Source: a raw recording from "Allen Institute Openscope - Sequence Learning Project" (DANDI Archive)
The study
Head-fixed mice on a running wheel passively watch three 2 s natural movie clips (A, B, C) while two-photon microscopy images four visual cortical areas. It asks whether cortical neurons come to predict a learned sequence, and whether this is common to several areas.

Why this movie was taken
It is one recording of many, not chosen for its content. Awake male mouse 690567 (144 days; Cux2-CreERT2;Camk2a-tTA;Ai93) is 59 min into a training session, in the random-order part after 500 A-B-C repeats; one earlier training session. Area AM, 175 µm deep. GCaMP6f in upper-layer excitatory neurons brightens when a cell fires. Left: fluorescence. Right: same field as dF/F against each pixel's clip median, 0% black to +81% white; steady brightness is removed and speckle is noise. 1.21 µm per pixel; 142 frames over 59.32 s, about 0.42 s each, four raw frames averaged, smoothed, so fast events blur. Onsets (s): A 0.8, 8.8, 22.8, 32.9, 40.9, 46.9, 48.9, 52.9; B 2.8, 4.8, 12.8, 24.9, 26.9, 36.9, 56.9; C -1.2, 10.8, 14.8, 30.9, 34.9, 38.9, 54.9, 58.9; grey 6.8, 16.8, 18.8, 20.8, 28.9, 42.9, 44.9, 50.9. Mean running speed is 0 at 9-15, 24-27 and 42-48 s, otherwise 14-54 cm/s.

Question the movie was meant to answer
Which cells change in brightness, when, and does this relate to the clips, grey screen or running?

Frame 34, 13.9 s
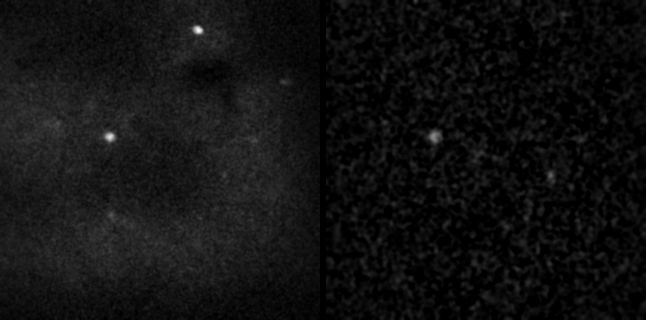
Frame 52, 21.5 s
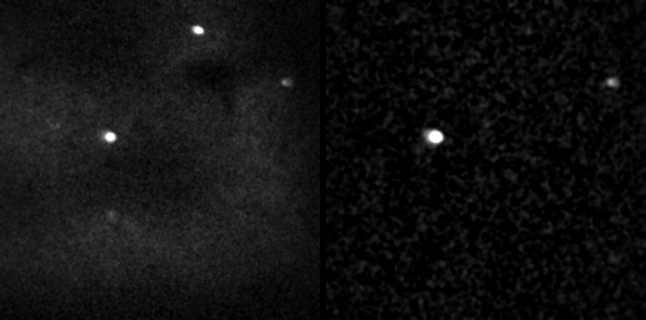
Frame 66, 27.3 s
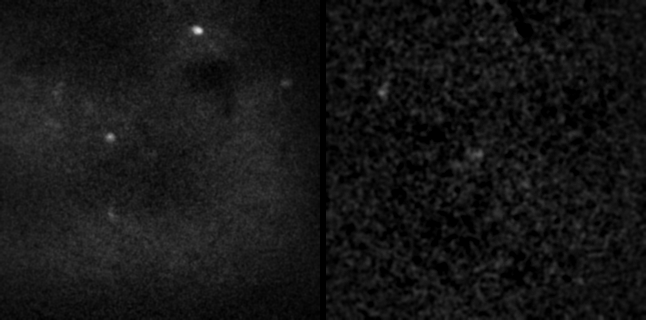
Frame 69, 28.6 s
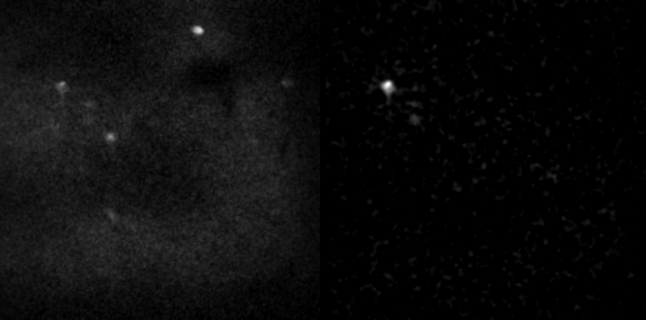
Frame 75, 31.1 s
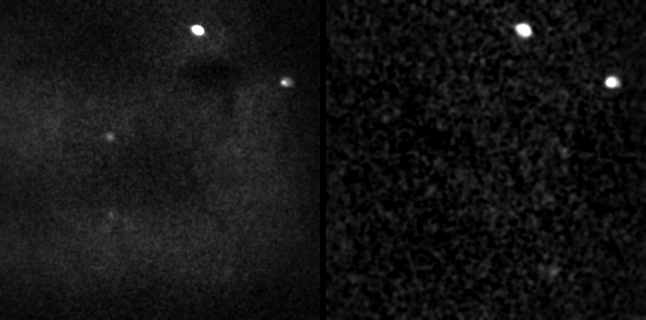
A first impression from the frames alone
Early-A responses appear after grey more reliably than after another clip. Seen: early-A somata rose within about 0.1-0.5 s of all four As that followed grey (9.3, 23.1, 47.1 and, weakly, 53.0 s). Among the other four As, a clear early rise is recorded only at 41.2 s, after C. They were quiet in the A at 32.9 s (after C) and almost silent at 48.9 s (after A), with none noted at 0.8 s (after C). The after-grey responses came both at rest and while running. Grey followed by C at 30.9 s drew no such response in this group, so a grey-to-image change may not be enough. Inference: these cells may need A plus a recent blank (contrast onset or release from adaptation), or A may be suppressed when it continues a sequence, since A normally follows C in training. This qualifies the notes' 'variable strength'. Eight trials and mixed cells make it only a lead.

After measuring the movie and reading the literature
Two early clip-A cells favour A after blank
In one recording of one mouse, two neurons that fire at the very start of movie clip A did so after all four blank screens but in only two of eight cases after another clip; four days later one of them also fired in all three A clips that followed clip B, so that cell does not need a blank.

Two excitatory neurons in mouse area AM fire at the very start of movie clip A. The first reader noticed that they did so more reliably after a grey screen, and the pixels bear this out. Above 4.5 noise SD, they responded in 8 of 8 cell-trials after grey and 2 of 8 after a clip. The two exceptions are real: cell 8 at 40.9 s after C (10.8) and cell 15 at 48.9 s after A (6.6). With eight trials and cells picked after the fact, p of 0.014-0.043 is optimistic.

Movement, repeated frames and saturation do not explain it, nor does the choice of region size or panel. Averaging four raw frames could shrink a brief peak by about a third, not abolish it. The excerpt is the weak point: one minute of a 20 minute random block.

The claim covers these two cells only. Five late-A cells show no grey effect, and the one grey-to-C onset did not drive the early cells. Late-A cells vary strongly between trials too, so variation alone needs no context.

The field was imaged in the same mouse three days earlier and four days later, and the cells were placed by image correlation. Earlier, cell 15 responded in 1 of 1 A after grey (8.1) and 0 of 3 after clips; cell 8 was silent in 4 of 4 A. Later, without any grey-to-A trial, cell 8 responded in 3 of 3 A after B and 0 of 4 after C or A, at rest throughout. A blank is thus not required for cell 8. Cell 15 gave small responses regardless of clip in that session. No other mouse repeats the pattern.

Untested: the cause. Clip frames, gaze, pupil and a pre-training recording were unavailable. Held out from the discovery movie, 'weaker after C' is not significant (p 0.095, 0.45), which lowers the learned-sequence reading. I favour ordinary short-term adaptation to the content of the preceding item (about 40%), with gaze or arousal (20%) and chance (18%) as serious rivals.

The record does not report this and no linked paper was found. The nearest opened paper, PMC10724159, shows in V1 that suppression is largest after a matching grating and gone by 2 s; what is left as new is a two-cell example in AM. The decisive test is to sort every random-block A by preceding item, before and after training, with gaze, and to compare the last frames of B and C with the first of A.

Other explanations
(1) A recent blank is required (first reader): about 10%. Refuted for cell 8 by 3/3 B>A; cell 15 also responded to A>A twice (6.6, 5.0). A blank that only helps is not excluded, above all for cell 15 (grey 5/5 over two sessions, clips 2/13 over three).
(2) Trained C>A transition suppressed: about 10%. For: C>A above 4.5 SD in 1/6 (cell 8) and 0/6 (cell 15) over three sessions. Against: held-out C test not significant; A>A, untrained, is weak in cell 8 (0/4); B>A, untrained, is 0/4 in cell 15.
(3) Recency of A: adds little alone; rho 0.45, p 0.31 (cell 8), -0.23, p 0.61 (cell 15).
(4) Running, arousal or gaze: about 20%. Cell 8 v running rho -0.41, p 0.32; late-A v running 0.51, p 0.19; cell 8 v late-A -0.57, p 0.14. In rec_16015510 cell 8 still differed by context at zero speed; in rec_16015462 cell 15 fired at 46 cm/s after grey, not at 48 cm/s after C. Running speeds are 3 s means. Gaze is untested.
(5) Chance with post hoc cells and 8 trials: about 18%.
(6) Motion, saturation, projection or averaging: about 2%. Averaging four raw frames can cut a brief peak to about 0.65 of its best case depending on phase (simulation); it cannot turn 10-16 SD into under 2.

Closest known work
Nearest: PMC10724159 (opened passages): two-photon, mouse V1, gratings or brief natural movie segments. In the grating data, suppression is largest when the immediately preceding stimulus matches in orientation and phase, with no influence beyond 2 s. Same: short history dependence; natural movies used. Different: V1 population magnitude, flashed at 3/s, no trained order. Left as new: only an example of two AM cells with a clip after grey compared with a clip after a clip.
PMC9981605 (opened passages): V1 gratings, higher gain for unexpected items; model needs adaptation plus expectation. No blank, not AM.
PMC12803279 (opened passages): V1 preprint separating local history from global expectation with gratings.
PMC10849505 (opened passages): V1 layer 2/3, trained ABCD gratings separated by grey, focus on omissions.
PMC7043888 (opened passages): natural image change task with grey gaps; different question.
PMC3789212 (opened, but the search words found only a reference list; abstract): specificity of contrast adaptation in mouse V1.
PMC2860500 (not opened; abstract start): response in areas 17/18 depends on the preceding image.

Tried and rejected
Population-wide onset effect: cells rising within 0.9 s after grey>A (1,3,4,4) overlap C>A (4,3,1) in the main movie, and grey>B or grey>C do not stand out. Late-A cells: no effect. Recency alone and running alone: not significant. Blank required: rejected for cell 8.
Held-out tests on the two other sessions: C low p 0.095 and 0.45; A low 0.14 and 0.43; B high 0.014 (cell 8) but 0.74 (cell 15). Only the cell 8 B result survives, and it was chosen after looking. The earlier pooling of grey with B (p 0.0024, 0.016) is dropped as post hoc.
Cross-mouse test too thin: the rec_16015644 candidate gives C 16.6, B 1.2, C 5.8, grey 7.2, grey 16.6.
Other measurements against: cell 8 gave 4.5 SD at grey>B 38.9 s in rec_16015462, so it is not perfectly A-only; late-A cells also vary greatly between A trials (mean 1.0-16.8), so strong trial variation needs no context. The first registration script failed, replaced by patch matching.

